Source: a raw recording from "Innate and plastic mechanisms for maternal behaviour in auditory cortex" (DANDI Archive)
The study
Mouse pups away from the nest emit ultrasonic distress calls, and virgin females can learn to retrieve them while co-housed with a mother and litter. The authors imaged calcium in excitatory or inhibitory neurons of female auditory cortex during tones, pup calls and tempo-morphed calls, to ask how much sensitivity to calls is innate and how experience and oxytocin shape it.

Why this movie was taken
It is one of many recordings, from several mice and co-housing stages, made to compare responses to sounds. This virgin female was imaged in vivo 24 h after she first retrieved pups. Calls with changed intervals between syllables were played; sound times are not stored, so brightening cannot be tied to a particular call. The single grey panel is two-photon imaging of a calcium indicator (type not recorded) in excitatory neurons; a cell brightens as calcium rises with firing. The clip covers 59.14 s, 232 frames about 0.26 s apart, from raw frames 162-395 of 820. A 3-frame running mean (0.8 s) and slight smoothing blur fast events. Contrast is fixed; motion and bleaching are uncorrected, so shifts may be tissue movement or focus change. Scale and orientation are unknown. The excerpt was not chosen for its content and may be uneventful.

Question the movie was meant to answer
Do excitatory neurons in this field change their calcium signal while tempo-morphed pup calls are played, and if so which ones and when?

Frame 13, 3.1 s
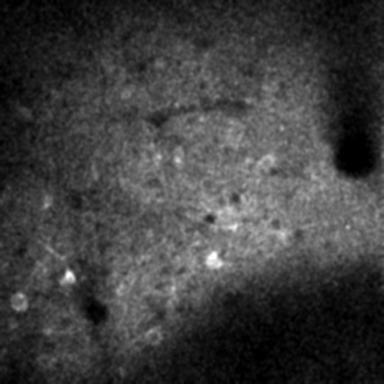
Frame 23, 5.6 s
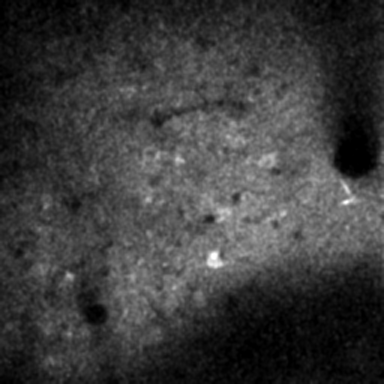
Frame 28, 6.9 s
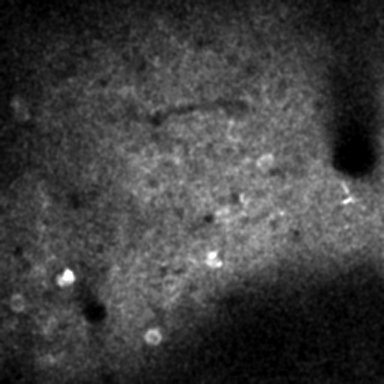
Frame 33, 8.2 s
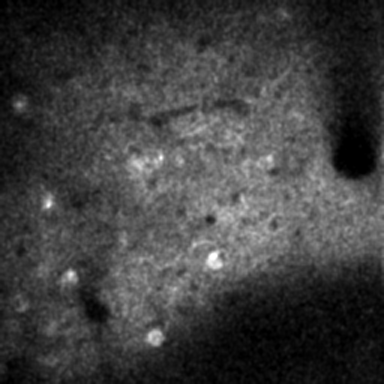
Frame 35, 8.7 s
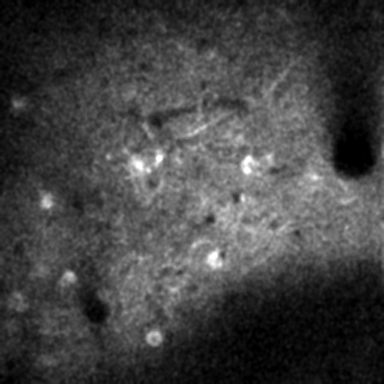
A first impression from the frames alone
Two excitatory somata share a cadence of roughly 4 s, and the vessel-side cell usually leads. Seen: by the note timings, the vessel-side soma is high near 1.8, 3.3, 6.7, 11.3 and 14.6 s. The ring-shaped soma is high near 1.8, 3.8, 7.3, 11.8 and 15.9 s. In four of five pairs the vessel-side cell is bright first, by about 0.5-1.3 s. The earlier notes compared the ring cell only with the farthest ring-shaped cell and did not report this pairing. Inference: both may follow one repeating drive (call trains or a slow cortical rhythm), with one cell responding early and the other late or after summation. Known: auditory cortical neurons differ in latency and in onset or sustained firing. The pairing breaks later: the vessel-side cell rises weakly near 31.5 s without the ring cell, and the ring cell bursts at 55.8-58.5 s without the vessel-side cell. A fixed one-way connection is therefore unlikely. Five pairs with a 0.8 s running mean are few.

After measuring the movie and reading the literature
Two brain cells flash together, lag unproven
In one minute of mouse auditory cortex, two cells brighten near the same five times in the first 18 seconds, but there is no steady 4-second beat, one cell clearly starts first in only two of the five events, and the cause of the pairing could not be tested.

First, what failed or could not be run. No sound times exist, the raw unaveraged frames are not available, and the same two cells cannot be found active in the other two movies of this mouse. My own favoured reading, that both cells join group episodes, was not borne out at these events: 2, 4, 5, 2 and 6 of nine other cells started near the five events, no more than chance (summed p=0.13).

What is seen is simple. Beside a small vessel shadow one excitatory cell brightens at 1.79, 3.58, 6.91, 11.26 and 14.59 s; a ring-shaped cell brightens at 1.79, 3.84, 7.42, 11.78 and 15.87 s. These are local transients, and a steadily bright neighbour suggests that focus held until about 16 s. A small process adds to the ring's 11.8 s event but does not explain it.

There is no steady 4 s beat in this pair: gaps run from 1.8 to 4.4 s and autocorrelation side peaks are 0.25 or less. The vessel cell peaks first in 4 of 5 events, but its rise starts first in only 2 of 5; three are tied. The ring takes longer to reach its peak in 3 of 5. The longest lag also depends on which peak of a double vessel burst is paired. The 0.8 s running mean could not create the flashes, but in a simulation with equal starts and unequal burst lengths 29% of peak lags were 0.5 s or more.

Evidence on coincidence is mixed. Circular shifts give p=0.06-0.19. Jittering bursts gives p=0.005-0.025 in the first 18 s but 0.07-0.11 over the whole clip, and the pair was chosen by eye. After 18 s the relation is gone (r=0.18, p=0.46). An asymmetry measure favours the vessel cell first. A tighter partnership exists elsewhere: the ring and a left-edge cell correlate at r=0.80 with no lag, while vessel-ring ranks seventh of 55. Only 9 of 55 pairs pass burst jitter.

All five other movies show modest clustering of cell rises, marginally in two. This is general background, not a repeat of the pair. Irregular ensembles and heavy-tailed pair correlations in mouse auditory cortex are known (PMC6737089), and mixed early and late responders too (PMC2214813). The source paper could not be opened.

My conclusion: two bursty cells, active in one period, with a lag explained at least partly by slower rise. Whether a shared drive exists, and which, is untested. An ordinary observation resting on five events.

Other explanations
(Not exclusive; cause and form are separate questions.)
(1) Coincidence between two bursty cells, chosen after looking: about 25%. For: nothing significant over the full clip, breakdown after 18 s. Against: burst jitter in 0-18 s p=0.005-0.025; random placement puts all five ring peaks within 1.28 s of a vessel peak in 8.6% of draws, and the mean distance is as small in 1.7%.
(2) Real early and late responders to one drive: about 15%. For: asymmetry, 4 of 5 peak lags positive, no foot reversed. Against: 3 of 5 feet tied, half-rise reversed in event 1, and the 1.28 s lag depends on pairing with the first of two vessel peaks (about 0.25 s with the second). The same asymmetry towards tl18 is not independent, as tl18 follows ring.
(3) Playback as the cause of either: cannot be tested, no sound log. Against a fixed interval locked to these cells: 1.8-4.4 s gaps, few events at 32-54 s.
(4) Motion, focus or raster timing, 0-16 s: under 5%. Row offset is about 0.04 s (inference).
(5) Direct connection: under 3%; too slow.
(6) Temporal averaging: cannot create the transients, but can create or hide lags of one or two frames.

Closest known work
Nearest opened: PMC6737089 (passages read): two-photon imaging of mouse A1 L2/3 and L4; ongoing and evoked activity show heavy-tailed pairwise correlations and irregular ensembles of variable size. Same: a few strongly co-active cells, irregular group activity. Differs: tones or silence, no pup calls, no two-cell order. Left as new: only this particular pair and its uneven lags, which are not established.
PMC2214813 (passages read): unanaesthetised rat auditory cortex; transient, delayed, sustained and off responses, mixed among neighbours. Same: neighbours can respond early or late. Differs: spikes, brief tones, tens of milliseconds, no pairing.
PMC8387235 (passages read): same paradigm, hypothalamus; cites the source paper; no such pairing.
PMC13326863 (search abstract only, not opened): small movements shape auditory cortex activity; an untested drive.

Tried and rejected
Fixed period: autocorrelation peaks low. A phase scan gave different best periods per movie (7.0, 3.35, 7.9, 6.2, 3.5, 5.1 s); four of six had p 0.015 or less, against my no-rhythm reading, but its null destroys synchrony so I give it little weight. Recruitment of other cells at the five events: not above chance. Circular-shift count of significant pairs (31%) overstated coupling; jitter gives 9 of 55, and c208-c240 (r=0.75) has p 0.29 or more. Ring 11.8 s event as pure contamination: rejected. Window centroid lags -0.17, -0.06, 0.57, 0.11, 0.26 s: no stable delay. Deconvolution assumes a 1 s decay. Cannot be run: sound alignment, unaveraged frames, full 820-frame correlogram.

